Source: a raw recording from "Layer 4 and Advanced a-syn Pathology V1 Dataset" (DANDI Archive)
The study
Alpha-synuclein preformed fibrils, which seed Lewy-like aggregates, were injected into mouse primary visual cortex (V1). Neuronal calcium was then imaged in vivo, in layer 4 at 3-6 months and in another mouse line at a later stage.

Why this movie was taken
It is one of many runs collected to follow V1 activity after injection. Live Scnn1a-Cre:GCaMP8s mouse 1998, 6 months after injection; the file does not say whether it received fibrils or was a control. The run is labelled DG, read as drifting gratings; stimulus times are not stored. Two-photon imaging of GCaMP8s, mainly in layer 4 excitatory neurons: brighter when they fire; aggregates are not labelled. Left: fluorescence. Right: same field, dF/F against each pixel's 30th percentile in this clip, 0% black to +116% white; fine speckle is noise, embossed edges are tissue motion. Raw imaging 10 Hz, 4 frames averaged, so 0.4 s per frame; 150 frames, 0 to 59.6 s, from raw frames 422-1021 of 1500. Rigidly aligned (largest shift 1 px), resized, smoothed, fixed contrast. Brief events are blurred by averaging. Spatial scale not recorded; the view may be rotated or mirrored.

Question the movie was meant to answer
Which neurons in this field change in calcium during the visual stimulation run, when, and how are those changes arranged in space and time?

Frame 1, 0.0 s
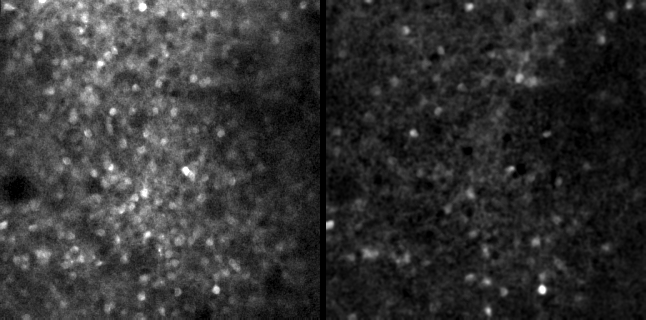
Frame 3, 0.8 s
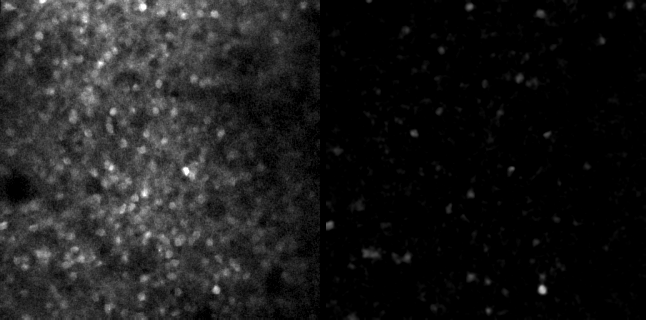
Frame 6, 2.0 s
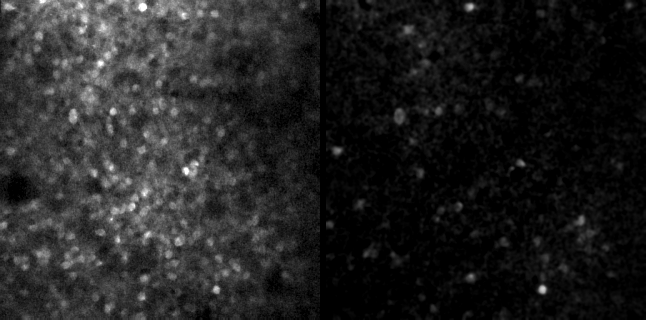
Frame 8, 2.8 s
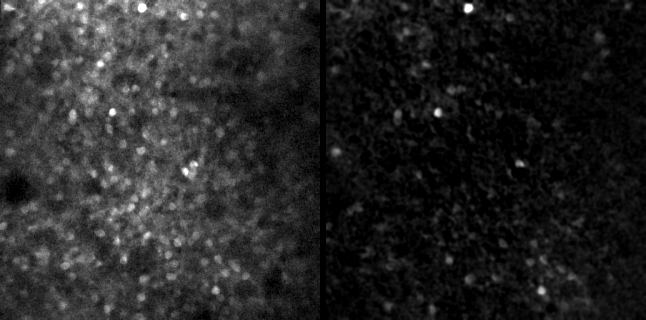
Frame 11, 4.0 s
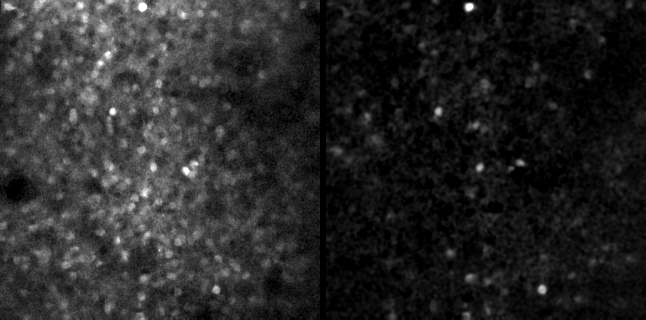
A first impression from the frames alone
A neuron that may prefer the dip phase of the 4 s cycle. In the frames this soma is a dark spot at 0.0 s, when the shared haze is high. It then stands out in or near several low-haze frames: 22.0, 40.8, 42.4, 49.2, 54.4 (very strong) and 57.6 s. It is weaker in several high-haze frames (20.4, 45.6, 47.6 s), although 38.8 and 56.0 s are exceptions. Its rise at 53.6 to 54.4 s, while haze and neighbours are low, cannot be a share of the common signal. If the 4 s rhythm is grating timing (inference), the cell could be an OFF, offset or inter-stimulus neuron, or one released from suppression when the grating ends. Layer 4 contains OFF-responsive cells, so the type would be plausible. The unusual point is one cell in apparent antiphase inside a field that otherwise rises together. A single-field impression from selected frames could be chance, and low haze makes any active cell look more isolated.

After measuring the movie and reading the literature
Suspected 'between-stimulus' neuron keeps no fixed timing
A mouse visual-cortex cell that seemed to brighten in the pauses of a 4-second rhythm was brighter at the rhythm's low point than at its high point in only 2 of 15 cycles, so this one-minute clip shows no steady preference for the pauses.

What could not be tested comes first. There is no stimulus log and no trial order, and only 15 cycles of a longer run are here. A dip response in 5 of 15 cycles would be missed by the fold test every time, and a weak one (40 units) in every cycle nearly always. The conclusion is therefore limited to one cell in this one-minute clip, and to a strong, regular preference.

In primary visual cortex, calcium across this field rises and falls every 4.0 s, probably with the gratings (inference). The reader proposed that one neuron near the centre prefers the troughs, as an offset or inter-stimulus cell would.

The cell and its strongest event are real. From 53.6 to 54.4 s its brightness climbs from 416 to 590 units while the ring of tissue hardly changes and the field is low; no lateral shift explains it. It is not a share of the common signal.

A regular preference is not there. The corrected cell is brighter at the cycle's haze minimum than at its maximum in 2 of 15 cycles, and peaks in the trough in 5 of 15, where chance gives 6. The folded trace is flat (p=0.87), and halves of the data disagree. Its relation to the haze is weakly positive under three subtractions of the fluorescence panel, and stays so without clipped frames or the 53-58 s burst; in the right panel minus the ring it is about zero. The same kind of fold finds timing elsewhere: 38 to 44 of 350 spots here pass p<0.001 in two runs, mostly in phase with the haze. Strong dips in all 15 cycles (70-100 units) would have been detected in 80-100% of simulations.

Processing can account for the rest of the impression, but not for the 54 s rise. Each pixel is compared with its own 30th percentile in this excerpt; the cell was more active later, so at 0 s it sits at baseline and looks black. When haze is low, an active cell looks isolated: frames called weak and prominent have similar corrected brightness. Averaging four raw frames blurs events under 0.4 s.

Against this reading, the two strongest peaks, 54.4 and 57.6 s, have lowish haze. The 54 s rise is steepest where population responses usually start, but a step at 53.2 s precedes that, so its cause is open.

The nearest opened paper reports reliable shared neuropil signals beside less reliable somata; nothing is left as new. Fibril treatment of this mouse is unknown. Two other somata, one here and one in another movie of this mouse, peak late, but off-phase counts do not exceed chance.

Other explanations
1) OFF, offset or inter-stimulus neuron active strongly in most cycles: about 3%. Against: 2 of 15 cycles, p=0.87.
2) Offset or dip response in a minority of trials (one direction) or weak in all: about 12%. For: 54.4 s event. Not excluded by the tests. Cycle-to-cycle correlations at lags 1-11 (-0.33 to +0.22) show no repeating trial order, but that order is unknown.
3) Motion or focus change: about 2%. Shifts 0.4 px or less; axial motion not measurable.
4) Wrong neuropil subtraction hiding antiphase: about 3%. Coefficients 0, 0.7, 1.0 agree; right panel minus ring is -0.03.
5) Display processing alone: explains the dark spot and the 'standing out', not the 54 s rise, which is in raw-scale fluorescence.

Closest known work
Nearest: PMC5519560 (opened, passages). V1 neuropil responses to gratings are more reliable than neighbouring somata and contaminate them (scale about 0.6). Same: rhythmic shared haze beside a less reliable soma. Differs: layer 2/3, no fibril model. Nothing is left as new.
PMC7092962 (opened, passages): about 90% of layer 4 cells respond to gratings; 6.5 s stimuli, 13 s blanks. Retrieved passages describe no offset cell.
PMC9072422 (opened, passages): ON and OFF domains in mouse V1, about 25% of data from layer 4; receptive-field mapping, not grating offset.
PMC8643497 (opened, passages): fibril-seeded mice, hyperreactivity to whisking in S1; different area and question.

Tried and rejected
- Neuropil coefficients 0, 0.7, 1.0 and 18 mask positions/sizes: no antiphase.
- Clipping check with unclipped pixels or frames, and removal of 53-58 s: same sign.
- Event detection at z>4 found no target event (its difference noise is large), so peaks and rises were listed directly.
- First anti-phase screen: 1 cell, null mean 4.35.
- Same-mouse field matching failed.
- r=-0.91 spots in 16239376: dark spots (F 42, ring 90), over-subtraction.
- Correlation-based injections: 70-100 units turned r negative in 91-99% of trials if in all 15 cycles, 67-72% if in 5; the fold test was weaker.

